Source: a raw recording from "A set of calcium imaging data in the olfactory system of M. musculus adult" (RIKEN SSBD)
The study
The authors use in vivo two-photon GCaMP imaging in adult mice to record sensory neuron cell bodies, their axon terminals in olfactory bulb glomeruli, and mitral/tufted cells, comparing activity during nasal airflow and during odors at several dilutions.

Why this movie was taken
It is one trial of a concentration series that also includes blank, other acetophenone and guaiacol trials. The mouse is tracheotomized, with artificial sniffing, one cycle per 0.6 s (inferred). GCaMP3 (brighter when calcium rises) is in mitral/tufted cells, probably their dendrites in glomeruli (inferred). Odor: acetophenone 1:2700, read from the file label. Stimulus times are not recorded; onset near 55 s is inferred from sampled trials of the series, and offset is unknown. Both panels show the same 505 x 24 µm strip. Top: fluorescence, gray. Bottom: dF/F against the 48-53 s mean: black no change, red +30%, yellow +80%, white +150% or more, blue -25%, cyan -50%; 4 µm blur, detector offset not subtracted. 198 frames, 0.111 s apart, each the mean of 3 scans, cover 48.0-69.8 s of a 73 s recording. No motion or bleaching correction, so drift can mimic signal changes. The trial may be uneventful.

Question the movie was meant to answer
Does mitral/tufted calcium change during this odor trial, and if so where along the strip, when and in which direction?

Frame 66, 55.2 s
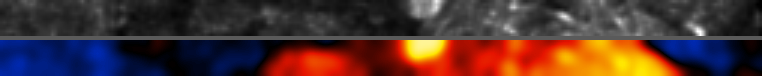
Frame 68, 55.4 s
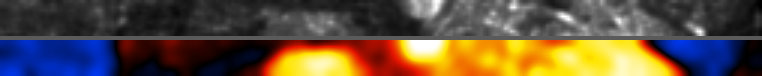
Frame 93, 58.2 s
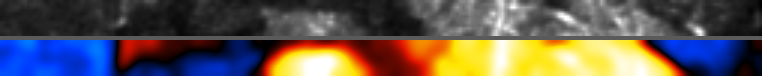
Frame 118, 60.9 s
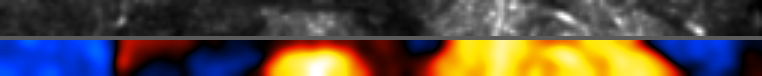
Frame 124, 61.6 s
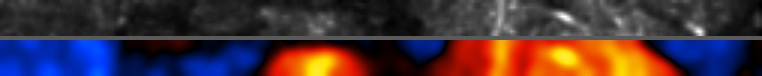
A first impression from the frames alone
Odor abolishes the airflow rhythm of a glomerulus from the first odor-laden sniff. Frames: the far end swung by about ±8% with each sniff before the odor. It missed its first crest at about 55.4 s, in the same sniff as the excitation elsewhere, settled near -25% by 56.2 s and kept swings of only about ±1% for roughly nine sniffs. The notes say the blank keeps the rhythm and 1:100 repeats the loss. Established: glomeruli inhibit one another through interneurons, and some odors reduce the activity of some receptors. Inference: loss of both mean level and modulation suggests that airflow-driven input was removed or fully shunted, rather than a constant amount subtracted. Acetophenone might suppress mechanically driven activity in these sensory neurons directly, a less obvious alternative to lateral inhibition and close to the study's airflow-versus-odor theme.

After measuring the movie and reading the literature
An odor nearly silences a glomerulus's airflow rhythm
In one mouse, one patch of the smell centre that normally pulses with every artificial sniff went dim and almost stopped pulsing within the first sniff of acetophenone in both trials checked, then recovered; why it does so was not tested.

What could not be tested comes first: these movies show mitral/tufted calcium only, so they cannot say whether the odor acts on the sensory neurons or through inhibition in the bulb. No terminal imaging, drug or airflow control was available.

What is seen concerns one glomerulus in one mouse. In clean air it pulses with each artificial sniff, about ±8% at 1.665 Hz. When acetophenone 1:2700 reaches the strip at about 55.1 s, it skips its next crest in the same sniff that excites other structures, and settles at -24% with a swing of 1.2%. All 9 odor sniffs counted were smaller than the smallest of 11 before the odor, and 18 of 18 tiles of the patch lost the rhythm. It begins to return at about 61.3 s and is normal by about 62 s. Acetophenone 1:100 gives the same result, again 9 of 9 sniffs and 18 of 18 tiles. The blank gives 1 of 9 and 0 of 18; guaiacol excites this glomerulus, 0 of 9 in both trials.

Defocus and motion fail: the patch keeps its spatial pattern (r=0.96) without shift. Clipping, cancellation of phases and frequency doubling fail too. Averaging three scans costs about 5% at this rate, equally before and during odor. 'Abolishes' is too strong: 16% remains at 1:2700 and 10% at 1:100.

Several measurements narrow the claim. Rhythm falls whenever the mean falls, in this glomerulus (rho 0.78, n=75 windows) and in the right one (rho 0.84, n=83), which dips even in the blank and in both guaiacol trials. After guaiacol the left glomerulus itself runs at about half rhythm. In x 130-185 the link is weak (rho 0.48). So the loss of rhythm goes with suppression in two glomeruli rather than being a special action of acetophenone. It excludes a fixed subtraction without a threshold, but not inhibition below spike threshold or GCaMP3's insensitive foot.

The source is probably Iwata and colleagues 2017, not available to read. The nearest opened paper, PMC8059884, reports suppressed mitral/tufted calcium together with reduced glutamate, and weaker inhalation coupling at higher odor concentration. PMC11908152 explains purely suppressed glomeruli by inhibition between glomeruli. What is left here is a clean sniff-by-sniff example of a known kind. The novel reading, that acetophenone cancels the mechanical response of the sensory neurons, remains untested.

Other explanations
1. Less drive from the sensory neurons (receptor-level inhibition or adaptation), about 45%. For: first-sniff onset; near-equal depth at two dilutions (-0.24, -0.23) though excitation elsewhere is wider at 1:100; PMC8059884 found suppressed calcium often with reduced glutamate. Against: no axon data here; both depths are near floor, so equality says little. 
2. Lateral or feedforward inhibition, about 40%. For: strong excitation in the strip starts in the same sniff. Against: adjacent x 130-185 kept its rhythm; PMC8059884 finds little support. Neither decides. 
3. Rhythm hidden by spike threshold or GCaMP3 nonlinearity: a contributor to either, about 50%. For: the residual is small and in phase. Against: amplitude falls gradually with mean. 
4. Defocus, motion, bleaching, display clipping: <3% (recovery by ~62 s). 
5. Airflow interruption: <2% (x 130-185 amplitude ratio 1.02; excited glomeruli pulse on). 
6. Cancellation by averaging pixels of different phase, or a shift to twice the sniff rate: <2%; 18 of 18 tiles lost amplitude and the 3.33 Hz component fell too (0.45 -> 0.18). 
7. Acetophenone specificity only apparent, with few trials: cannot be dismissed; 2 acetophenone, 1 blank, 1 other odor.

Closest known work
Nearest opened: PMC8059884. Glutamate and calcium imaged together in mitral/tufted tufts; suppressive calcium often comes with glutamate below baseline, attributed to OSN adaptation, receptor-level inhibition or lost external tufted drive; inhalation coupling of glutamate falls with concentration. Left as new: only the sniff-by-sniff following of a suppressed glomerulus's clean-air rhythm, which I did not see in the passages read. 
PMC11908152 (opened): purely suppressed mitral/tufted glomeruli, explained by interglomerular inhibition; awake, no sniff rhythm in passages read. 
PMC6597857 (opened): artificial inhalation; seeing suppression depends on baseline activity. 
PMC3432043 (opened): rat intracellular recordings; odor changes respiration-synchronized patterns, and such spiking mainly reflects afferent input. 
PMC13116878 (opened): airflow-driven basal activity allows graded decreases. 
PMC7335155 (opened): odor-odor antagonism in OSNs; inhibitory responses seen in glomeruli. 
PMC6474342 (Economo 2016): not in the open collection. Inagaki 2020: only as cited in opened papers.

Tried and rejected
Focus or motion, clipping or saturation, pixel-phase cancellation, frequency doubling: rejected. Averaging 3 scans (0.111 s) lowers 1.665 Hz by about 5% equally in all periods, and the strip is the same throughout, so averaging and excerpting cannot make the change; projection is not involved in a single-plane strip (inference). The dF/F map keeps the detector offset, so true fractional changes are larger than quoted. 
Against the first reading: (a) not total abolition, in-phase residual 16% and 10%; (b) rhythm loss is not unique to acetophenone: the right glomerulus dips in the blank (mean ratio 0.81, amplitude 0.55) and in both guaiacol trials (0.78/0.50 and 0.77/0.42); this glomerulus is at about half rhythm after guaiacol (2 of 2); (c) 1 of 9 blank cycles fell below the pre-odor minimum (0.207 against 0.251); (d) the blank is not inert: x 190-262 rises (mean ratio 1.43 in gray units), so it is a clean negative only for the left glomerulus; (e) x 190-262 also loses rhythm at 1:2700 (mean 0.82, amplitude 0.39) but is excited at 1:100 (1.36, 1.43), so only the left glomerulus is suppressed at both dilutions; (f) mean-amplitude link weak in x 130-185. Searches for the source text failed.

